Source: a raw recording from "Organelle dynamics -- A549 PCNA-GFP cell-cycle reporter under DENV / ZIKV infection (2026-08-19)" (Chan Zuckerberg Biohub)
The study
Live A549 human lung adenocarcinoma cells, endogenously tagged with PCNA-GFP, were left uninfected (well B2) or infected at MOI 5 with dengue (B3) or Zika virus (B4); 70,000 cells were seeded per well. They were imaged in 3D on the mantis label-free and light-sheet microscope, 25 fields per condition.

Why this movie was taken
It is one of 25 fields of the dengue well, in a collection made to follow cell-cycle state and cell structure during infection; it was not chosen for what it shows. Left: PCNA-GFP fluorescence (white), a reporter of DNA replication foci in S phase. Right: label-free phase of the same field, one plane. 67 frames, 30 min apart, from 5 h to 38 h after infection, so virus was added before filming; 0.227 µm per pixel. Fluorescence is a projection that may not span the cells' whole depth, shown with gamma 0.55 and fixed contrast; the brightest parts can saturate. Bleaching, drift and focus are uncorrected. No channel reports which cells are infected. Fields of one well may overlap and are not independent replicates.

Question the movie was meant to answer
Do the PCNA signal, cell-cycle progression, and the shape and number of cells change over this period in the dengue-exposed well, and if so how and when, compared with the uninfected and Zika wells?

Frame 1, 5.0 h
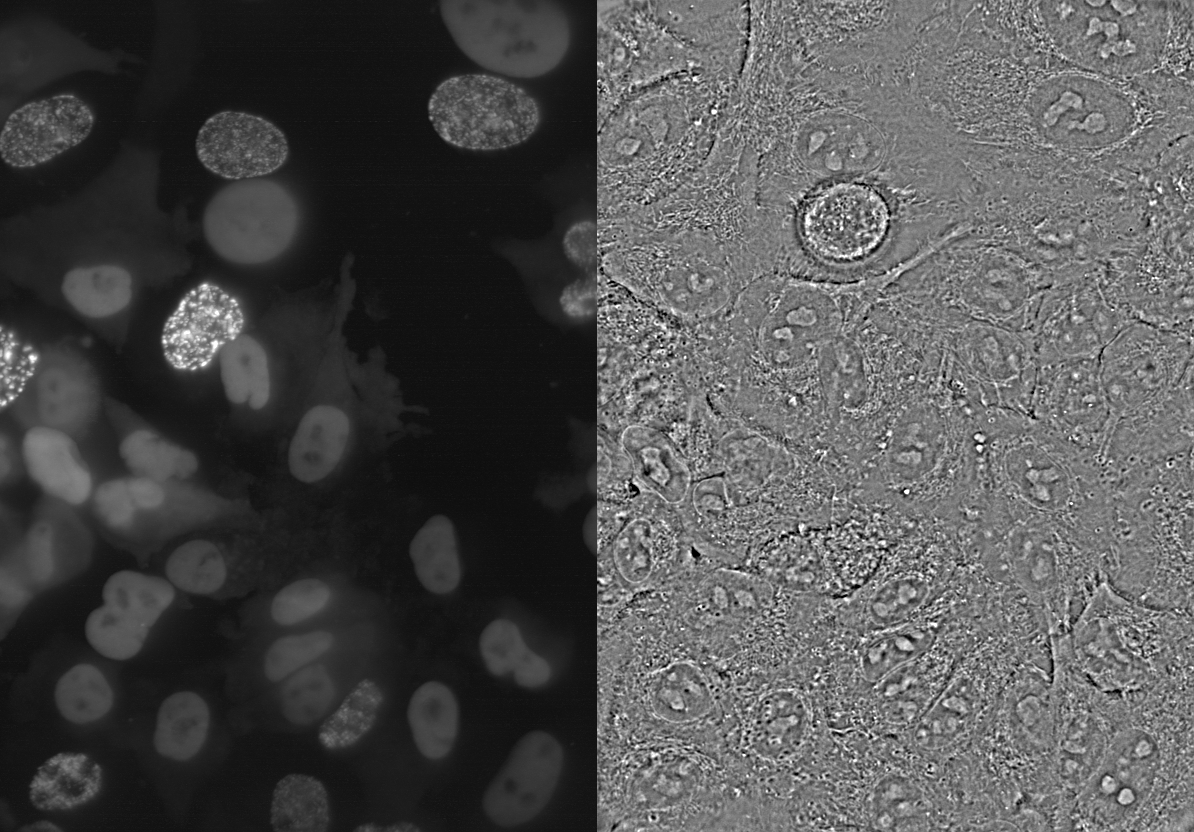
These A549 cells form a nearly confluent epithelial sheet that is still cycling, with neighbours out of step with one another. PCNA is the sliding clamp that holds DNA polymerases on the template. In G1 and G2 it is spread through the nucleus, while in S phase it gathers at replication sites, fine and numerous early, then fewer and coarser as heterochromatin is copied.

Roughly ten nuclei show this punctate PCNA. Three near the top carry fine foci, so they are replicating but not yet at the very end of S, and two at the left have large, intense foci, probably mid-to-late S. The other labelled nuclei are diffuse, so G1 and G2 cannot be separated from one frame; their dark gaps match the nucleoli seen in phase. Many cells, mostly in the right half, have nuclei in phase but no visible PCNA, so the reporter samples only part of the sheet. One cell has rounded up, and its PCNA fills the whole disc with no separate nucleus, which fits mitosis after nuclear envelope breakdown, although no chromosome plate is clear.

Dengue is an RNA virus known to replicate on ER membranes in the cytoplasm, so it does not need the host's replication forks, but it may still disturb the cycle through stress or antiviral signalling. At 5 h most cells are spread, with intact nuclei and no obvious widespread damage. That fits an early stage of infection, but cannot show which cells, if any, are infected.

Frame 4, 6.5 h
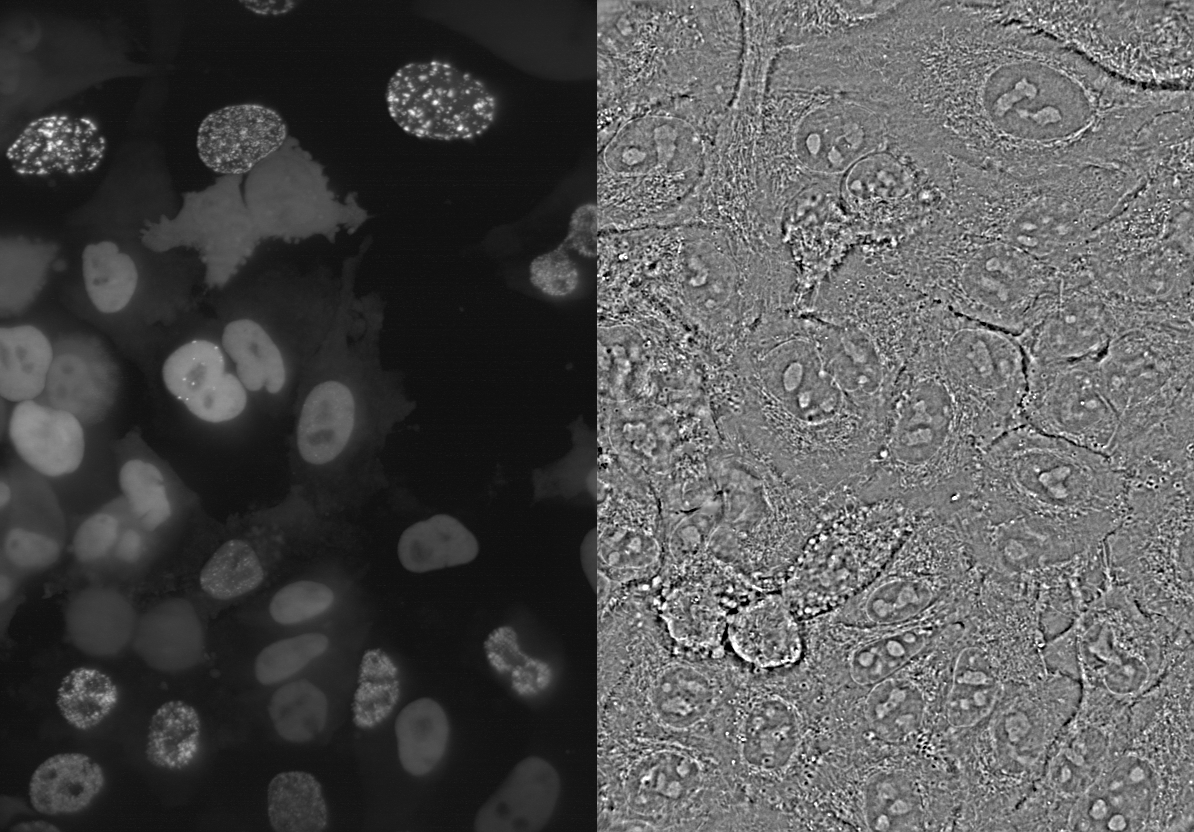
The cell cycle is running through all its stages here. The rounded cell was in mitosis: it split into two daughters by 5.5 h, and these then re-spread with ruffled edges. PCNA still fills them evenly at 6.5 h, although phase shows a nucleus re-formed in at least one, so nuclear re-accumulation probably lags behind envelope reassembly. A lobed, diffuse nucleus lower left must have been in G2, since its PCNA spread through the cell by 6.0 h and two round daughters followed by 6.5 h.

The brightest S-phase nucleus gathered PCNA into fewer, larger foci, then lost nearly all of them between 6.0 and 6.5 h, and the one at the left edge had done so by 5.5 h. Clamps were probably unloaded as the last late-replicating DNA was finished, marking entry into G2. Two upper nuclei coarsened within 1.5 h, so they are moving into late S. Several diffuse lower nuclei gained foci, so they were in G1 and have begun S phase. These cells show no block to replication or division, but their infection status is unknown.

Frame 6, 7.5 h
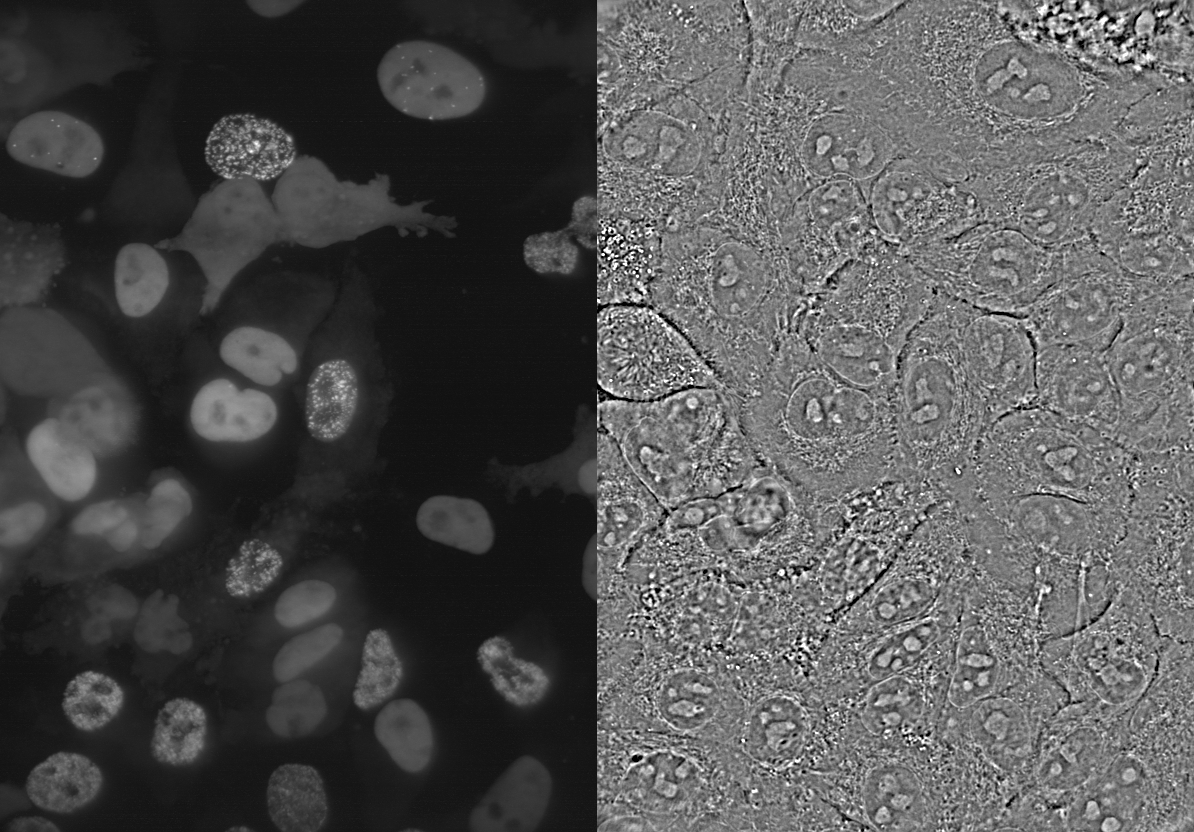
S phase is ending in some cells as it starts in others, so the sheet is still moving through the cycle. Two upper nuclei, densely filled with bright foci at 6.5 h, lost most of them by 7.0 h and keep only a few spots in diffuse PCNA. The central nucleus has now lost its last ones too. All three have probably unloaded clamps from nearly all their replicated DNA and are entering G2. The oval nucleus beside the central pair went the other way, from faintly textured to clearly punctate within an hour, which fits S-phase entry.

At the left edge, a bright diffuse nucleus present at 7.0 h has given way to dim, cell-wide PCNA in a sharply bordered cell, so its envelope has probably broken down for mitosis. In the upper-right corner another large nucleus lost its boundary at 6.5 h and its cell is round at 7.0 h and ruffled at 7.5 h, so it has probably passed through mitosis. The upper daughters, about 2 h after division, still show little nuclear enrichment of PCNA despite re-formed nuclei in phase, suggesting slow re-import. Infection status remains unknown.

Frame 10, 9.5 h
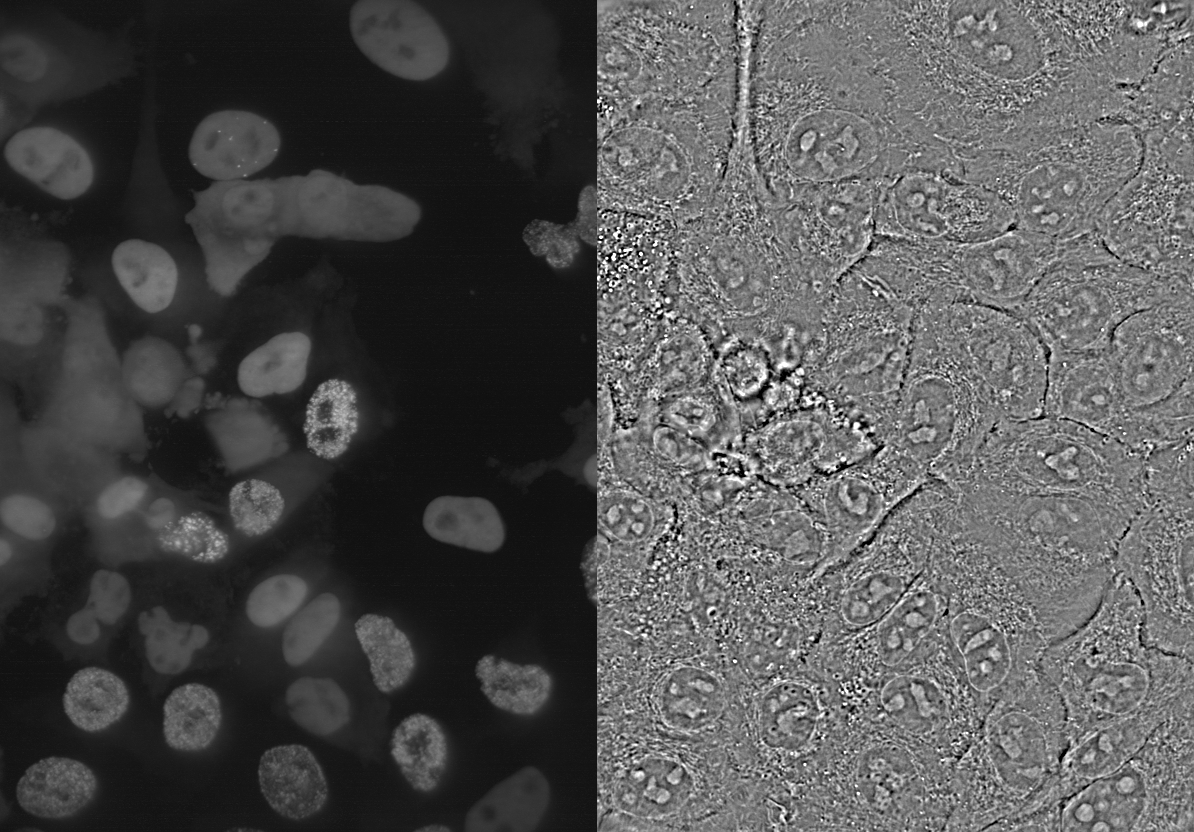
Three cells pass through mitosis in this interval, while others enter or finish S phase. The lower nucleus of the central pair, free of foci since about 6.5 h, stays diffuse through 8.0 h. PCNA then fills a rounded cell at 8.5 h, as expected after envelope breakdown, and two daughters with blebbing edges are present by 9.5 h, so its G2 lasted about 2 h. At the left, the mitosis suspected at 7.5 h gives two blebbing daughters, and a bright neighbouring nucleus also loses its boundary before its cell divides and re-spreads.

The top-centre nucleus runs through late S: its foci become fewer and larger, then almost vanish between 9.0 and 9.5 h, probably as clamps are unloaded. A lower-right nucleus gains foci within 30 min and another, left of centre, over about an hour, suggesting G1 cells starting replication.

Not every division ends cleanly. The lower-left daughters born at 6.5 h have rebuilt deeply lobed nuclei, one with a nearly separate small part, which suggests faulty chromosome segregation or envelope reassembly. The upper daughters now show faintly PCNA-enriched nuclei about 4 h after division, supporting slow re-import. Infection status is unknown.

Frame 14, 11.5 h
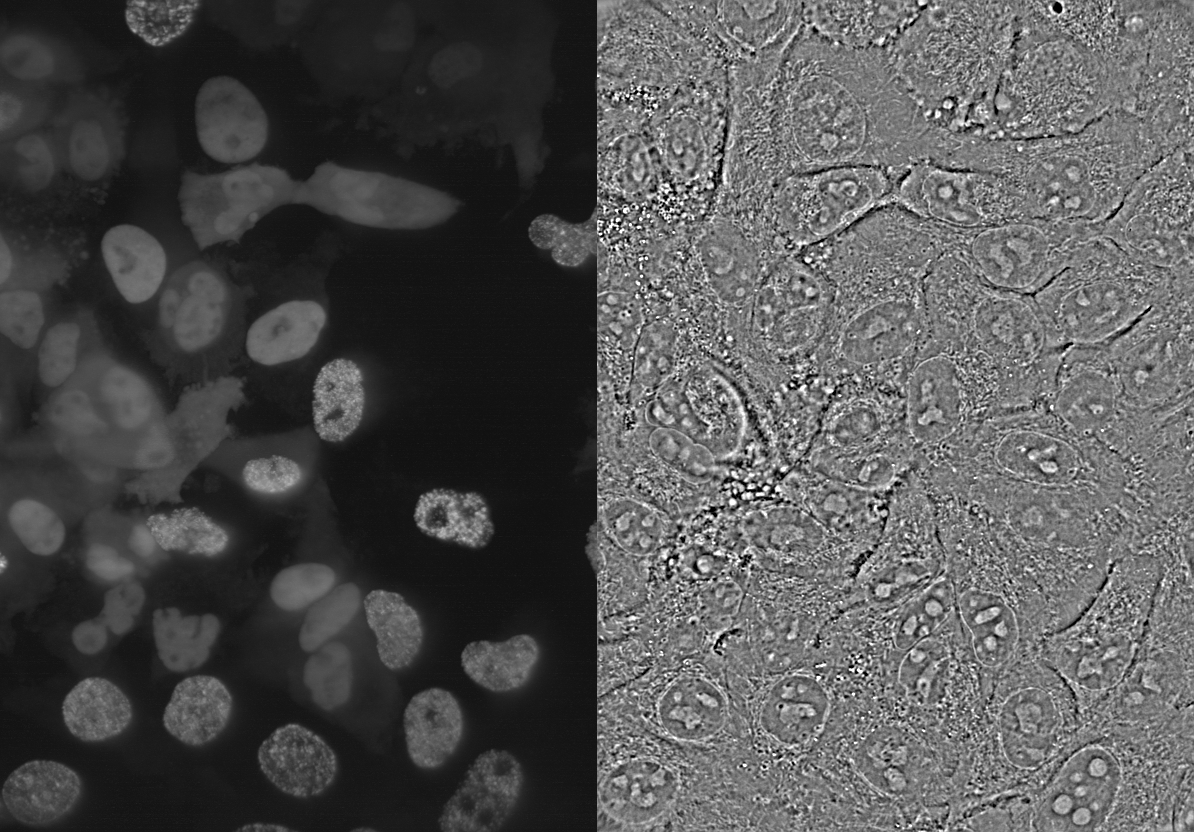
Replication and division both continue, and one cell shows how abruptly S phase can begin. The nucleus standing apart to the right keeps diffuse PCNA through 10.5 h, is packed with bright foci by 11.0 h, and has somewhat finer ones by 11.5 h. This fits a G1 cell loading clamps as origins fire together. Because it was coarse at first appearance, focus size in a single frame is a weak guide to S-phase stage. The far lower-right corner nucleus also gains foci, while the top-centre one loses its last, probably entering G2.

The two upper nuclei that lost their foci by 7.0 h now divide. The left one's boundary goes by 10.5 h, leaving two dim daughter nuclei, and the large top cell rounds up by 11.0 h, its PCNA diluted through it, and splits by 11.5 h. Their G2 phases lasted about 3.5 and 4 h.

PCNA re-import varies: one central daughter is nuclear-enriched within about 2 h, though its nucleus is lobed, while its probable sister is not, and the older upper pair remains mostly cell-wide about 6 h after division, still touching at a narrow junction. Infection cannot be inferred from that.

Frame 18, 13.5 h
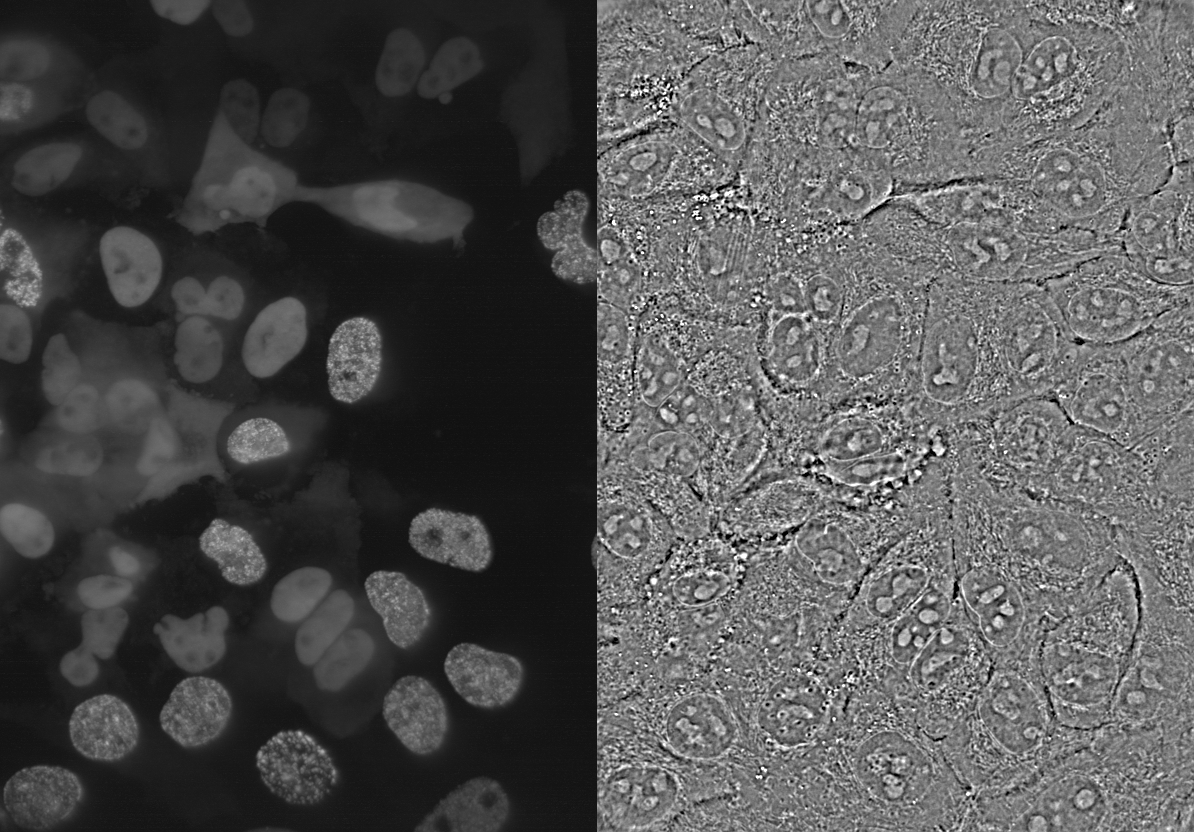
The sheet goes on replicating and dividing, and two new mitoses show how quickly these cells can pass through M phase. The top-centre nucleus, nearly free of foci since about 9.5 h, loses its boundary as its cell rounds at 12.0 h. Two dim nuclei sit in its place by 13.0 h, giving a G2 of roughly 2.5 h. To the right, a cell with no visible PCNA signal rounds up around a plate-like band at 12.5 h, and two nuclei lie there by 13.5 h, so PCNA counts miss some cycling cells.

The new top-centre daughters hold PCNA in their nuclei within about an hour, so slow re-import is not general. The older pair, still mostly cell-wide and narrowly joined about 8 h after division, is the exception, perhaps with delayed abscission.

In the isolated right-hand nucleus, coarse foci become finer and dimmer, while the bottom-centre nucleus coarsens, probably moving later into S. At the upper left edge a diffuse nucleus becomes clearly punctate by 13.0 h, as expected of S-phase entry. No widespread damage appears, and infection status stays unknown.

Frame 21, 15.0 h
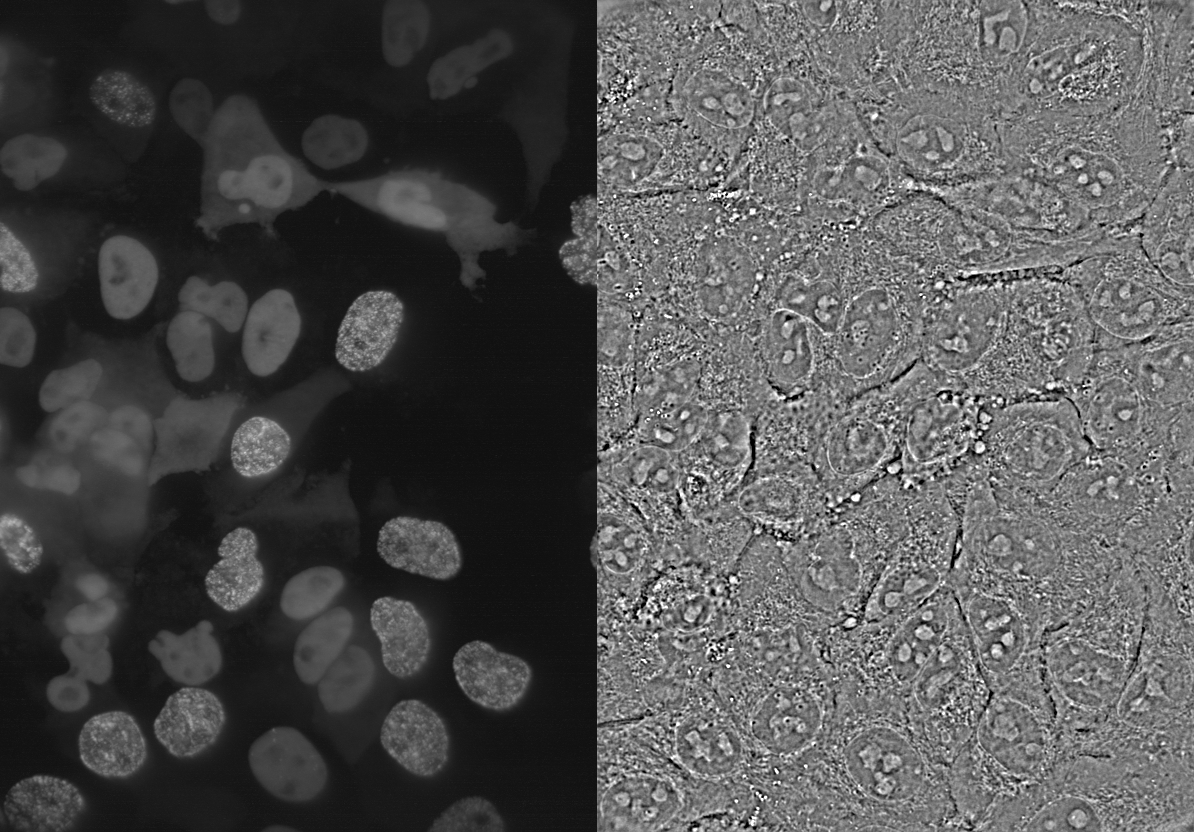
Replication starts in some cells and finishes in another, while no new mitosis is visible in this interval. The bottom-centre nucleus completes the late-S sequence: its coarse PCNA foci become fewer by 14.5 h and are gone by 15.0 h, leaving diffuse PCNA. Clamps have probably been unloaded from its last-copied DNA, so it is entering G2, which supports the earlier reading of its coarsening as progress through S. In the opposite direction, a left-edge nucleus turns from diffuse to punctate by 14.5 h, and one at upper left does so by 15.0 h, as expected when G1 cells load clamps at new forks.

A central S-phase nucleus becomes pinched into two lobes but keeps its foci throughout, so this is not division; crowding or cytoskeletal force probably deforms it. The long-joined upper pair stays mostly cell-wide for PCNA, but its junction thins while one cell extends a ragged protrusion, perhaps pulling toward abscission. Infection status remains unknown.

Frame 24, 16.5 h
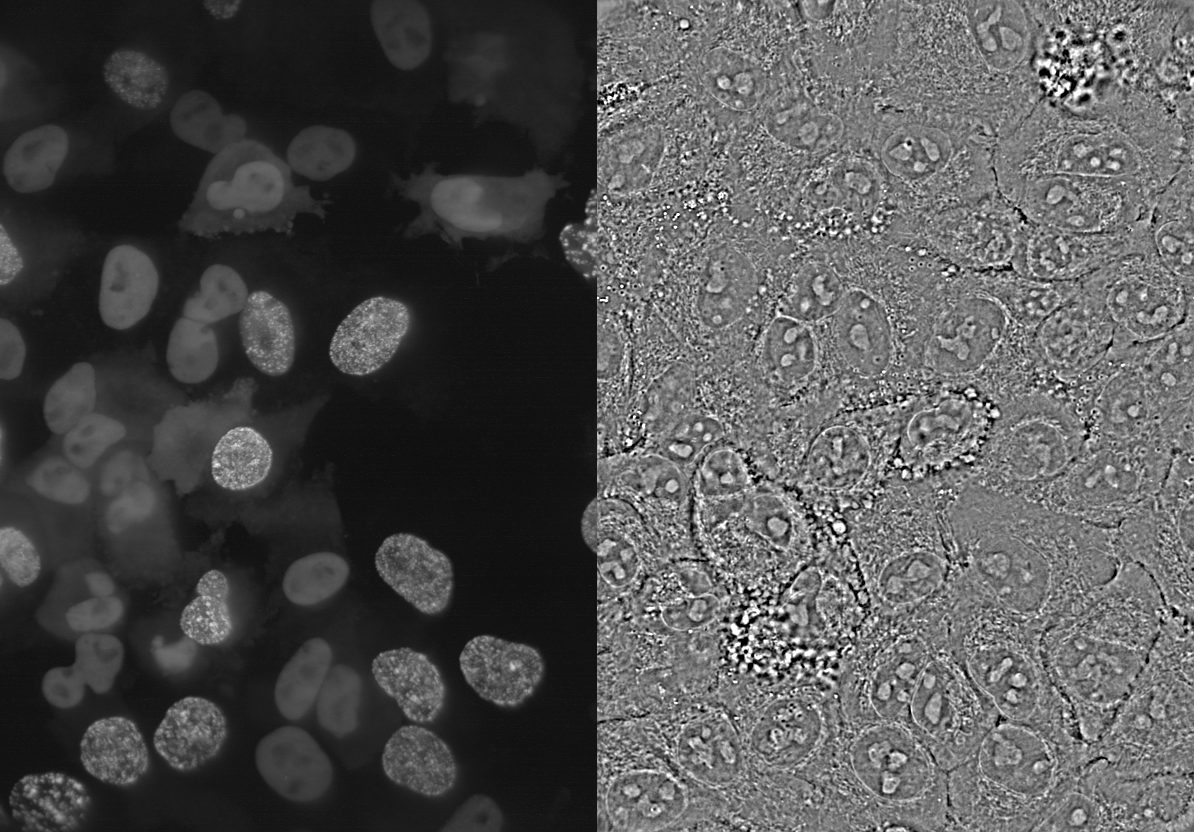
Cell death appears in this sheet for the first time, while replication and division continue around it. The upper-right cell with the misshapen, elongated nucleus collapses between 15.5 and 16.0 h into a mass of high-contrast blebs in phase, and its nuclear PCNA falls to a faint haze. Half an hour later the lower cell with the lobed nucleus shrinks to a small, blurred PCNA remnant beside similar blebs. Blebbing with nuclear collapse fits apoptosis, without a caspase or membrane marker to confirm it. Both cells were born during the recording: the first from the large top cell's division at 11.5 h, the second from the lower-left division at 6.5 h, and both carried abnormal nuclei afterwards. Faulty division is therefore a likely contributor, and dengue or stress could still have caused it.

The long-joined pair finally separates between 15.5 and 16.0 h, and its right-hand cell recoils, supporting delayed abscission. Below it, a PCNA-dim cell probably divides. The upper nucleus of the original central pair, diffuse since 5 h, turns punctate within 30 min, so this cell spent at least 11 h in G1 before replicating. The pinched nucleus's foci coarsen, probably later in S.

